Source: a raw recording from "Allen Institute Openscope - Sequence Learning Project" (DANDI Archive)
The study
Head-fixed mice passively watch three 2 s greyscale natural movie clips (A, B, C) while two-photon microscopy images several visual cortical areas. Sessions before, during and after training on the fixed order A-B-C ask whether cortical neurons come to predict a learned sequence, and whether this is common to several areas.

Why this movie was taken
It is one excerpt of many recordings, not chosen for its content. Awake male mouse 684475 (102 days; Cux2-CreERT2;Camk2a-tTA;Ai93), primary visual cortex, 275 µm deep, 62 min into its first recorded training session, in the random-order part after 500 A-B-C repeats. GCaMP6f in upper-layer excitatory neurons brightens when a cell fires. Left: fluorescence, fixed contrast. Right: same field, dF/F against each pixel's median in this clip, 0 to +76%; flickering speckle is noise. 142 frames, about 0.42 s apart (4 raw frames averaged), 0-59.26 s; 1.18 µm per pixel. Motion-corrected, cropped, smoothed; single plane. Mean running speed 0 throughout. Onsets (s): C -1.2, A 0.8, B 2.8, grey 4.8, C 6.8, C 8.8, B 10.8, B 12.8, grey 14.8, A 16.8, A 18.8, C 20.8, A 22.8, B 24.8, grey 26.8, B 28.8, A 30.8, A 32.8, C 34.8, A 36.8, C 38.8, grey 40.8, A 42.8, grey 44.8, grey 46.8, C 48.8, B 50.8, A 52.8, C 54.8, grey 56.8, B 58.8.

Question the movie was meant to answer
Which cells in this field change brightness, when, and does this bear any relation to the clip or grey screen being shown?

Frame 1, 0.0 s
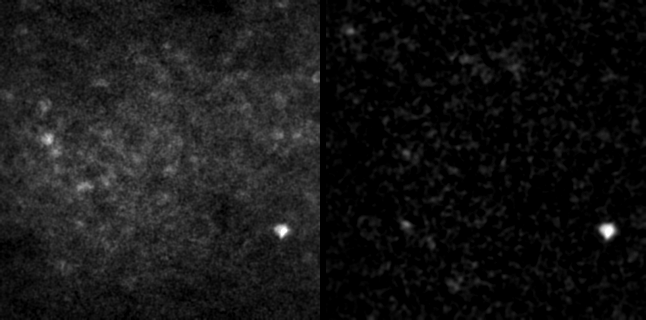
This field holds excitatory neurons of upper-layer primary visual cortex, at a depth probably near the layer 3/4 border. They receive visual drive from the thalamus and from one another, along with feedback from higher areas, and local inhibition generally keeps their firing sparse. When a cell fires, calcium enters through voltage-gated channels and binds GCaMP6f. Brightness therefore rises quickly and decays over several hundred milliseconds, so it reports recent spiking, not single spikes at this frame rate. After 500 ordered A-B-C repeats, the clips now come in random order, so responses can be compared with clip identity and with what the learned order would predict.

The network is mostly quiet, 1.2 s into clip C. One neuron, low on the right side of the field, is strongly active: it is the brightest cell in raw fluorescence and stands far above its own median. It may be responding to C, but its transient could have begun before the movie, and firing unrelated to the clip is equally possible. A few other spots are only weakly raised. The cells that look bright in the left part of the raw image show little dF/F, so that is mostly their usual brightness, set by indicator level or ongoing activity, not a new response.

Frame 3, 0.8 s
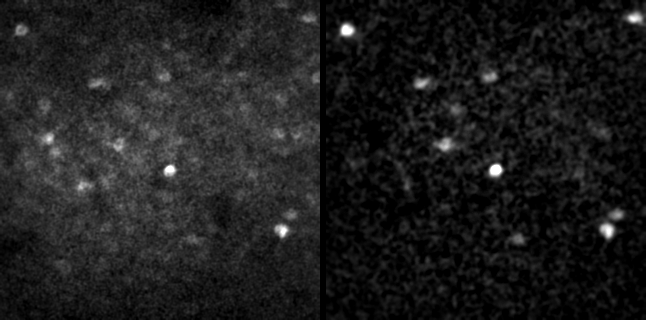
Different small groups of neurons fire in turn as clip C ends and A begins, so this sparse population is already changing its active members within a second. The central neuron goes from baseline to the display ceiling between 0.0 and 0.4 s and stays there, probably reflecting a burst of several spikes. It fires while C is still on, so A cannot have triggered it. Two weaker cells, one above it and one below, rise with it but have faded by 0.8 s, fitting brief firing followed by calcium clearance. The low-right neuron remains active.

By 0.8 s a second group has joined: cells near both upper corners, several in the upper-left half, and a dim neighbour of the low-right cell. Their rise falls at the C-to-A switch, so late C content, A's onset or spontaneous firing could explain it. Because A also follows C in the repeated training order, this transition alone cannot separate expectation from visual drive.

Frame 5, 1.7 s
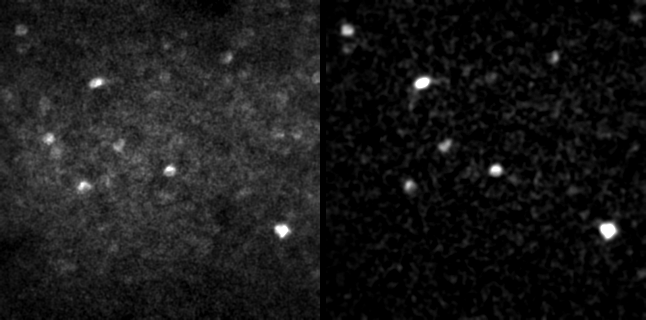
Activity passes to a new set of neurons during the first second of clip A, while some of the cells that fired around the switch fade. The elongated upper-left neuron, weak at 0.8 s, reaches the display ceiling by 1.3 s and holds it, which implies repeated spikes. Faint signal extending from its body is probably calcium in its dendrites. A neuron in the upper right fires only briefly, appearing at 1.3 s and mostly faded by 1.7 s, while one in the lower-left half rises at 1.3 s, 0.5 s into A, and stays up. Such staggered timing would fit different moments of A driving different receptive fields, but one presentation cannot exclude spontaneous firing.

The central neuron declines gradually, probably as its burst ends and calcium is cleared, and the upper-right corner cell is nearly back to baseline. The upper-left corner cell and a neuron left of centre fade more slowly. The low-right neuron instead strengthens. GCaMP6f would have decayed without further spikes, so this cell is firing across both C and A, which argues against a response to C alone.

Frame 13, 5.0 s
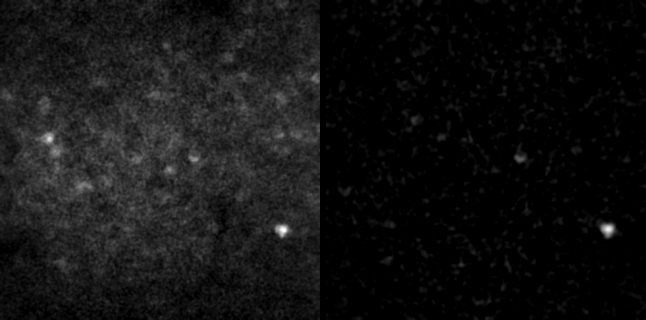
The active population thins out across clip B, and the field is nearly quiet as grey begins. The main new event came earlier, late in A: the central neuron, which had been declining, jumped back to the display ceiling by 2.1 s, so it fired a second burst. Having fired late in both C and A, it does not look selective for one clip. Its signal then fades through B and is close to baseline by 4.6 s. The elongated upper-left neuron also decays and is almost gone by 3.4 s, as expected once spiking stops.

A few cells fire weakly and briefly: one in the lower left from 2.1 s, two at upper centre peaking near the A-to-B switch, and one near the right edge during B. A neuron beside the central cell rises by 4.6 s, before grey, so grey did not trigger it. The low-right neuron weakens but stays raised, probably firing less. Grey is only 0.2 s old, too early to credit it with this quiet.

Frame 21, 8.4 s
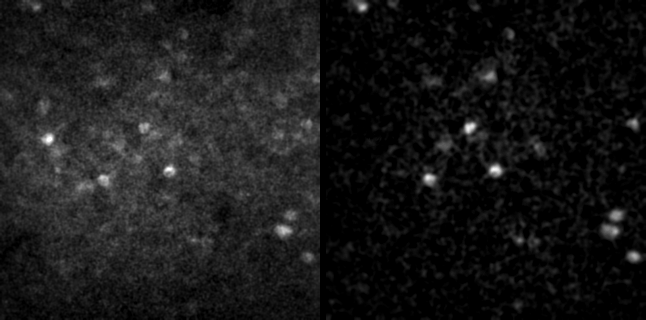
The network falls to its quietest state during grey, then re-engages as clip C plays, which would fit visual drive returning to these neurons. By 5.5 s only the low-right neuron stands out, and it declines until 7.1 s. Grey is not fully silent: a cell at the top edge fires by 6.3 s with no clip on. A cell at the lower-right edge appears at 6.7 s, too close to C's onset to assign.

Recruitment during C is staggered. By 7.6 s the neuron left of centre that fired at 0.8 s bursts again and the lower-right-edge cell reaches the ceiling. By 8.0 s a cell at the top edge, near the left corner, and the low-right cell's neighbour have risen. Between 8.0 and 8.4 s, three neurons around the centre jump up together. One is the central neuron; it and the neuron above it also fired 1.6 s into the previous C. Weaker cells at upper centre, the top and the right edge rose at that earlier moment too, so a small ensemble returns at the same phase of C. This favours a response locked to a moment in C, perhaps a feature reaching their receptive fields. The central cell's late-A burst still argues against strict selectivity for C, and two presentations cannot rule out coincidence.

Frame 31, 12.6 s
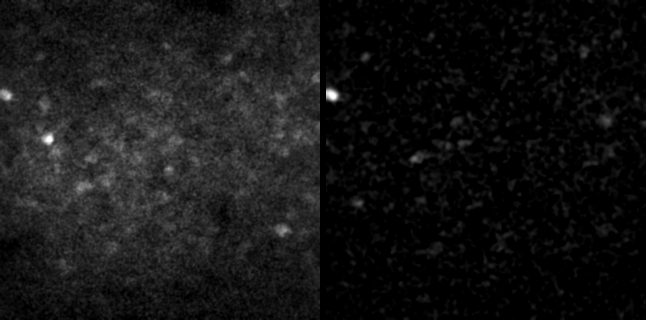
A small ensemble repeats its firing at the same phase of clip C, the clearest sign so far of drive by clip content. The three neurons around the centre fade within about a second of 8.4 s, then are active together again at 10.5 s, 1.7 s into the second C and before B begins. A cell near the right edge and two at upper centre also return, and most of these cells were active 1.6 s into the first C as well. A late feature of C probably reaches their receptive fields. Anticipation of A, which followed C in training, would fit the timing too, so this does not isolate prediction.

A second set follows as C ends. The neuron left of centre peaks at 8.8 s, falls through most of the second C, then bursts again at 10.9 s, as it also did at the end of the first C at 0.8 s. The upper-left corner cell joins it at 0.8 and 10.9 s. The next clip differed each time (A, C, B), so the end of C is the likely drive. The low-right pair does not share this timing: it fires at 8.4 s but is only faint at 10.5 s. The central neuron stays raised to 11.8 s, so it probably keeps firing into B.

The field then quiets until a left-edge neuron, dark at 11.8 s, is at the display ceiling by 12.6 s. The second B will test whether this is a late-B response.

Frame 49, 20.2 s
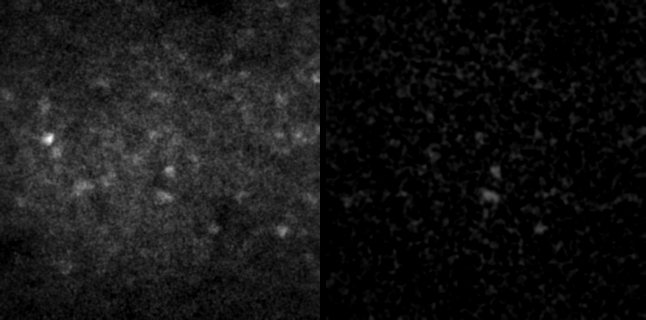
Strong bursts are isolated here, but a few weaker cells return at the same phase of a repeated clip. From 13.4 s, 0.6 s into the second B, the persistently bright neuron on the left fires so strongly that calcium signal fills its proximal dendrites by 13.9 s, probably by back-propagating spikes. It has nearly cleared by 15.1 s. The left-edge neuron stays dark late in this B, so a late-B response as strong as the first is unlikely.

During grey, a neuron just below centre is near the ceiling by 16.0 s, 1.2 s after the clip ended. It fades within the first A, bursts again at 18.5 s and is silent 0.8 s later, so it fires at least two separate bursts. C followed B in training, so an expectation signal is conceivable, but the earlier grey also followed B without a comparable event, and spontaneous firing is simpler.

A right-edge cell fires 0.4 s into the first A and again 0.5 s into the second. A cell near the top, at upper centre, fires at 18.5 s, 1.7 s into A, the phase at which it fired in the earlier A at 2.5 s. Both would fit drive by A. The elongated upper-left neuron is silent at 17.7 s, the phase where it fired before, weakening the case that A drives it.

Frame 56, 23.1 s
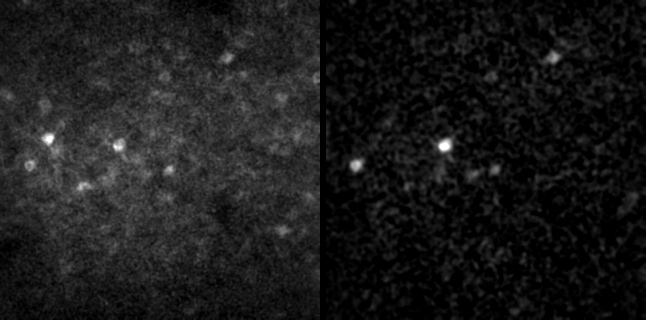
The network fires in short waves near clip switches, and single neurons keep their phase of A or C although the full late-C ensemble does not return. At 20.6 s, late in A, the upper-centre cell near the top fires briefly, 1.8 s into A; it has now fired at 1.7-1.8 s in all three A clips, good evidence that late A drives it. The central neuron rises with it, as it did late in the first A, and so does a cell touching the neuron just below centre. By 21.0 s the central neuron reaches the ceiling and cells left of it and near the right edge join. C is then only 0.2 s old. C's onset may add drive, but the rise began before it.

Most have cleared by 21.9 s. Around 22.3-22.7 s, when the central group fired in earlier C clips, the central neuron only decays and just the right-edge member is clearly raised. Unreliable firing of most members would explain this. The neuron left of centre instead bursts by 22.7 s, at the end of C, as it has at the end of every C so far. That makes late C its likeliest drive, though anticipation of A cannot be excluded.

By 23.1 s an upper-right neuron and a left-edge neuron join, 0.3 s into A. The latter's ring shape fits GCaMP6f excluded from the nucleus.

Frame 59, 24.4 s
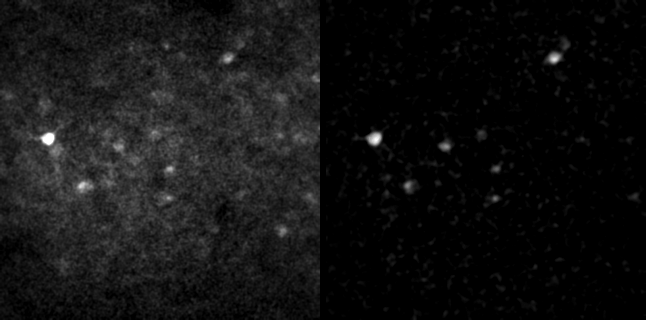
Clip A is accompanied by a relay of bursts in different neurons rather than by one synchronous response. The left-edge cell has nearly faded by 23.5 s, when a lower-left neuron jumps from near baseline to the display ceiling, 0.7 s into A. The same cell rose 0.5 s into the first A, and weakly 0.9 s into another at 17.7 s, so early A content may drive it with variable strength. It then dims over the next 0.9 s, as expected for one short burst followed by calcium clearance. The neuron left of centre stays at the ceiling until 23.5 s before declining, so it probably kept spiking into A. In the upper right, two neighbours peak in turn: the upper at 23.5 s, the lower at 24.0 s.

The persistently bright left neuron starts to rise at 24.0 s and fires strongly by 24.4 s, with calcium again visible in its proximal processes. Its last burst of this strength came during B, so it is not selective for B. B has not yet begun here; late A content, expectation of B or spontaneous firing could drive it. The elongated upper-left neuron again stays silent during A, further weakening the case that A drives it.

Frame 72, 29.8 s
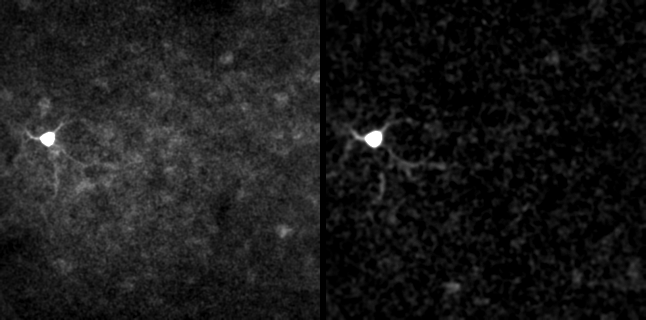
The persistently bright left neuron now gives good evidence for drive by clip content. Its late-A burst is decaying by 25.2 s, but it fires strongly again at 25.6 s, 0.8 s into B, stays at the ceiling to 26.9 s, and fades through grey. From a weak signal at 29.0 s it surges by 29.4 s, 0.6 s into the next B. With the burst that began 0.6 s into B at 13.4 s, that makes three consecutive B clips with onset at about the same phase, so a feature in B probably reaches its receptive field. No such burst was noted in the first two B clips, and the late-A burst still argues against strict selectivity.

The last two bursts both send calcium along several long dendrites, to a similar degree at 25.6 and 29.8 s and about twice as strongly as at 13.9 s. This fits back-propagating spikes that open voltage-gated channels there.

Most other cells do not repeat. Upper-right, top-edge and lower-right neurons are active by 26.1 s, but are near baseline at 29.8 s. Grey is nearly quiet by 28.2 s, and a neuron near the centre fires only briefly around B's onset.

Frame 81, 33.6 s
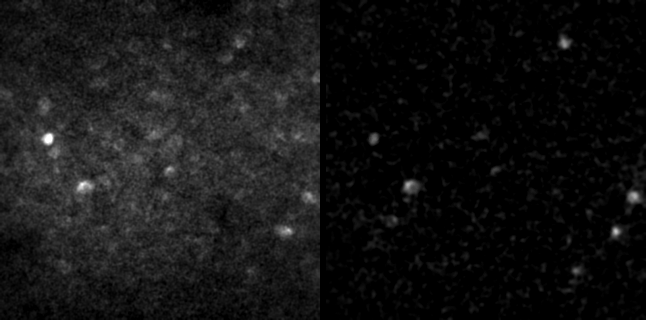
Two consecutive A clips recruit brief, staggered firing in small groups, and several cells return at phases of A seen before. The lower-left neuron bursts at 31.5 s and again, more weakly, at 33.6 s, 0.7 and 0.8 s into the two clips. It also fired 0.5 s into A at 1.3 s and 0.7 s into A at 23.5 s, so early A probably drives it. The upper of the two upper-right neighbours is active at 33.6 s, 0.8 s into A, close to its 23.5 s peak in an earlier A. The lower one is faintly raised at 31.9 s, 1.1 s into A, close to its earlier 24.0 s peak, though its signal during B argues against A alone. The central neuron and its neighbour above fire by 32.4 s, before the A-to-A switch; the central one also fired late in A at 2.1 and 20.6 s. The upper-centre cell near the top is raised again as this A ends. Reliability is partial, so spontaneous firing contributes too.

The persistently bright left neuron loses most of its dendritic signal by 30.3 s, but its soma holds the display ceiling until about 32 s. Thin dendrites clear calcium faster, and so long a plateau probably needs further spikes. It does not surge clearly late in A, so its 24.4 s burst is not a reliable A response.

By 33.6 s, cells at the right edge and beside the low-right cell have joined.

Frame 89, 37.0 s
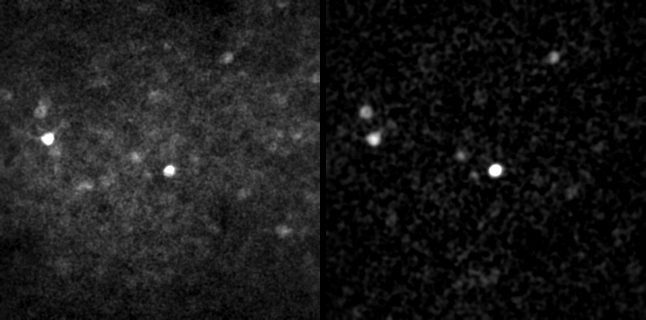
The two upper-right neighbours repeat their ordered firing in A, one of several repeats that make drive by that clip likely. The upper cell is active at 33.6 s and the lower at 34.0 s, 0.8 and 1.2 s into A, nearly the same phases as at 23.5 and 24.0 s. At 34.0 s a right-edge cell and the neuron just above centre also fire, as both did, more weakly, at 24.0 s. Successive features of A probably reach their receptive fields. The lower cell also rises again late in C, so it is not strictly selective.

The central neuron bursts by 34.5 s, 1.7 s into A and before C begins, so C did not trigger it. It has now fired late in several A clips. It decays by 35.7 s, then bursts again at 36.6 s, 1.8 s into C, the late-C phase it showed in the first three C clips. A neighbour to its left fires with it, and the right-edge member of the old ensemble is raised at 36.1-36.6 s. The other two central cells stay silent, so the late-C ensemble returns only in part. The central cell therefore prefers the later part of both clips and is not selective for one.

The persistently bright left neuron also strengthens from late C to 37.0 s, so mid-B is not its only active phase. The cell above it joins only at 37.0 s, 0.2 s into A.

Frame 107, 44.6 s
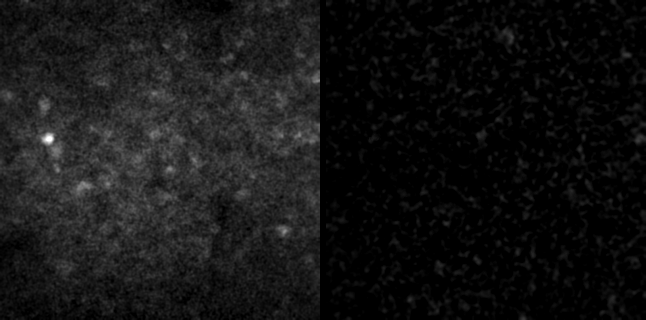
The network winds down from a few sustained bursts to near-silence, and it does so during a clip, so grey alone does not explain quiet. Early in A both upper-right neighbours rise at 37.4 s, 0.6 s into the clip, the lower to the display ceiling and the upper weakly. The lower was already raised at 37.0 s, but this surge needs new spikes, so the pair has now fired together in three A clips. The neuron just above centre bursts at 38.2 s, 1.4 s into A, near its phase in the two previous A clips, and again early in C. The upper-centre cell near the top fires at 38.7 s, late in A once more.

The persistently bright left neuron also peaks at 38.2 s, weakens, then recovers by 40.8 s, the end of C. The recovery requires new spikes, so it has several active phases and may be only partly visual. It decays through grey. The central neuron fades after 37.8 s and returns weakly at 40.8 s, as C ends. A near-left-edge cell fires at 41.2 s, 0.4 s into grey, possibly a response to the clip disappearing.

Early in the next A, different cells at upper centre and the right edge fire briefly, and the upper-right pair shows no clear activity, so even its A response is unreliable. At 44.6 s, 1.8 s into A, almost every cell is at baseline.

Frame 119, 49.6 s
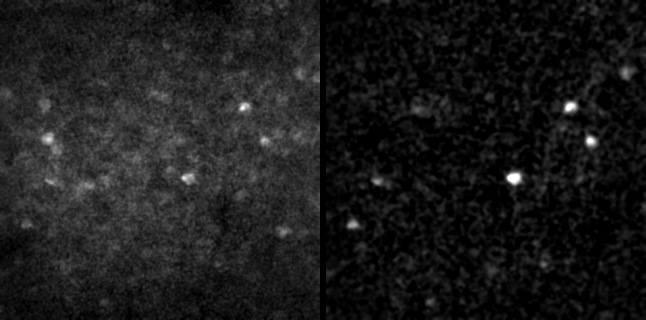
Neurons fire one after another through four seconds of grey, so some activity needs no clip. A neuron left of centre bursts at 45.0 s, only 0.2 s into grey, so late A or its end is as likely a cause as the blank screen. A cell near the left edge is at the display ceiling by 45.4 s, 0.6 s into grey, and has mostly cleared by 46.2 s. It fired 0.4 s into the previous grey too, so it may respond to the switch from clip to grey; grey following grey at 46.8 s does not recruit it. A neuron below the persistently bright left cell then rises, peaks at 46.7 s and stays raised. A lower-left neuron follows from 47.9 s and is strongest around 49.2 s, just after C begins. These later cells are more simply spontaneous or recurrently driven.

A neuron below and right of centre, not clearly active before, is already strong at 48.8 s, too early for C to be the cause, and strengthens by 49.6 s. An upper-right neuron is weak at 48.8 s, and both it and a lower neighbour are strong 0.8 s into C. They are different cells from the upper-right pair seen in A. C may drive them, but shared input or local coupling could also recruit both.

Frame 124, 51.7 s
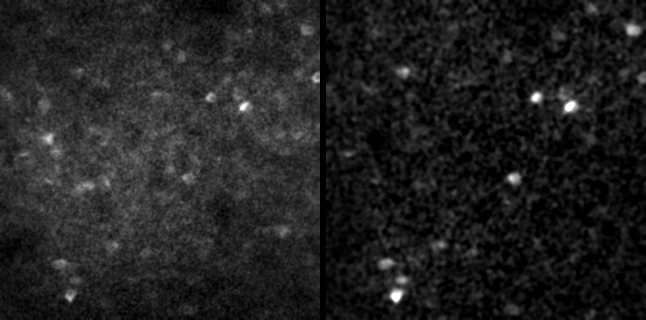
The network empties through late C, then recruits a scattered group nearly together 0.9 s into B. The neuron below and right of centre and the lower of the two newly active upper-right cells lose most of their signal by 50.4 s, as expected once spiking stops. The central group is quiet 1.6 s into C, with only a weak rise in its right-edge member, so the late-C response has largely failed in this C. Meanwhile a neuron below the persistently bright left cell fires at 50.4 s, another to its right at 50.9 s, too soon after B's onset for B to be the likely trigger. An upper-centre cell fires briefly at 51.3 s.

By 51.7 s the upper of those upper-right cells and the neuron below and right of centre have burst again, joined by a neighbour in the upper right, a lower-left cluster, an upper-right corner cell and others. The background rises slightly across the whole field without any shift of the tissue, perhaps neuropil activity from shared input. B content could supply it, but a spontaneous population event is possible. The lower upper-right cell stays silent, so those two are not tightly coupled. The bright left neuron has not surged, although its earlier B bursts had begun by 0.6-0.8 s into B.

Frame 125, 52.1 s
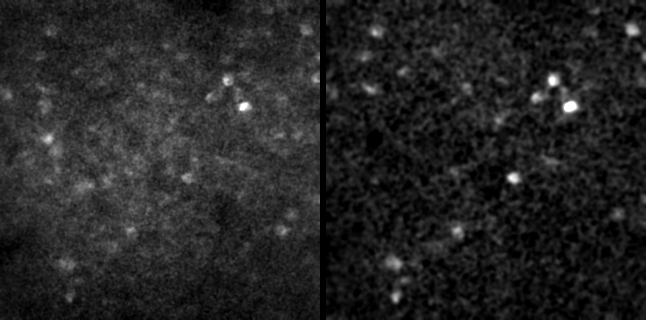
The mid-B event unfolds as a relay between neurons, not one synchronous volley. Three close neighbours in the upper right are at different stages: the left one has dropped from the display ceiling, the right one has strengthened, and the one above them jumps from baseline to the ceiling. The fading cell, like the lowest lower-left neuron, has probably stopped spiking and is clearing calcium. The right neighbour and the neuron below and right of centre must still be firing, since GCaMP6f would otherwise have dimmed.

New recruits include several weaker upper-left cells and one below and left of centre. The latter and one of the upper-left cells were also weakly active 1.4-1.5 s into B at 12.2 and 30.3 s, so B content probably supplies part of this drive. Most of the strong cells had not fired in earlier B clips, so added recurrent or state-related input is also likely. The neuron below and right of centre fired in the preceding C, so it is not selective for B.

The persistently bright left neuron remains near its median 1.3 s into B, within its earlier burst phase, which further weakens the case that mid-B content reliably drives it.

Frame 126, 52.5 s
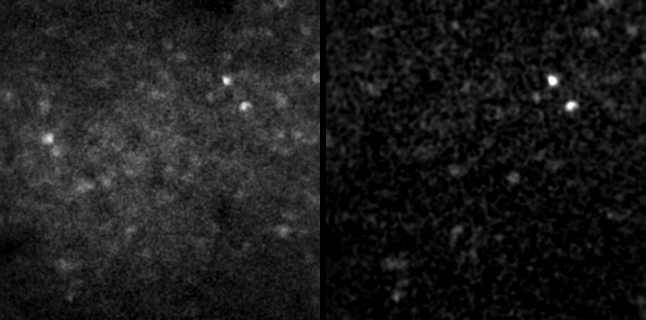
The mid-B population event collapses to two upper-right neurons, less than a second after most of its cells joined. The neuron below and right of centre falls from strong to faint within one frame interval, and the upper-left, upper-right corner and lower-left cells fade with it. This fits GCaMP6f clearing calcium after spiking stops, and the neuropil background dims too, so shared drive has probably dropped. B is still playing, so the end of the clip did not cause this. Recruited inhibition, adaptation or a change in B's content could have.

Of the three upper-right neighbours, the upper one holds at the display ceiling and brightens in raw fluorescence, so it must still be firing. The right one dims but stays strong, probably past its peak, and the left one is nearly gone. Late-B content or expectation of C, the trained successor, could sustain the upper cell, but so could spontaneous bursting. The persistently bright left neuron still shows no B burst.

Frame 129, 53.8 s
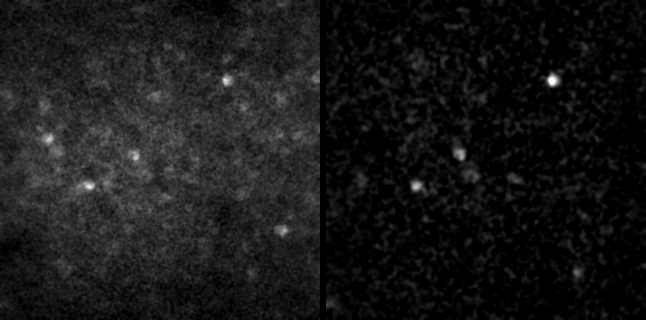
Firing hands over from the leftover mid-B group to a few new neurons during the first second of A, with one cell bridging both clips. The uppermost of the three upper-right neighbours was already firing in B, so A did not start its burst. It brightens further at 53.4 s, 0.6 s into A, which requires new spikes, and has begun to dim by 53.8 s. A's content may prolong this burst, but intrinsic bursting or recurrent input could too. Its right neighbour, strong at 52.5 s, is weak by 53.0 s and near baseline by 53.8 s, as expected once spiking stops.

By 53.8 s two neurons left of centre rise together from baseline, 1.0 s into A. The lower one touches the lower-left neuron that fired early in several A clips but is a different cell, which also fired at 50.9 s as B began. The usual early-A neuron stays silent here, as do the upper-right pair, so their A responses fail on this presentation. A weaker lower-right cell is active from 53.0 s, probably too soon after A's onset to be a response to it.

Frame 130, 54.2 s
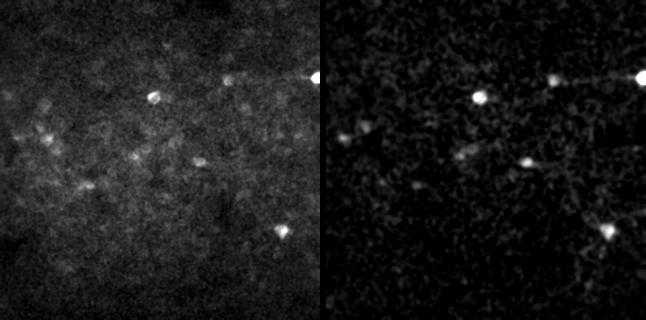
Several scattered neurons burst nearly together 1.4 s into A, while the previous group fades. Within one frame interval, cells at the right edge, upper centre, just right of centre and low on the right jump from near baseline to strong signal. The right-edge cell is strongest, and a thin process running from it toward the upper-right neuron is probably a calcium-filled dendrite. The low-right cell, the same neuron that was active for the first seconds of the movie, shows a triangular, pyramidal-like soma and faint processes. Back-propagating spikes could produce both patterns.

Such near-synchrony across distant cells suggests shared input, from a mid-A feature or from a spontaneous event. None of the strong cells had fired clearly at this phase in the preceding A clips, apart from the low-right cell's long activity at the start, so a spontaneous event is the simpler reading. The central neuron, which fired late in several earlier A clips, stays silent.

Of the two neurons left of centre, the lower has lost about half its signal, so its burst was brief; the other has dimmed only slightly. The uppermost upper-right neuron is also fading, consistent with calcium clearance as its long burst ends.

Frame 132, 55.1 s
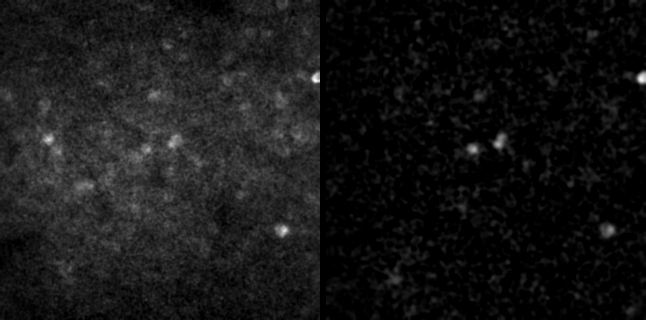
The late-A burst dies down quickly, and a smaller group near the centre takes over across the A-to-C switch. By 54.6 s, with A still on, the upper-centre, upper-right, just-right-of-centre and low-right cells have all dimmed, so shared drive had probably ended before the clip did. Signal in fine processes near the right-edge and low-right cells is lost first, fitting faster calcium clearance in thin dendrites. The right-edge cell stays at the ceiling until 54.6 s and then declines, perhaps after a larger burst.

At 54.6 s, 1.8 s into A, the upper-centre cell near the top fires again, a phase it has used in most of the A clips shown, so late A probably still drives it. A small neuron just beside the right one of the two left-of-centre cells also brightens at 54.6 s, before C, and is still raised at 55.1 s, while that pair fades.

A two-lobed signal nearer the centre, probably two touching neurons, rises from baseline by 55.1 s, 0.3 s into C. C's onset could drive it, or a response to C replacing the trained successor B, but spontaneous firing is equally possible.

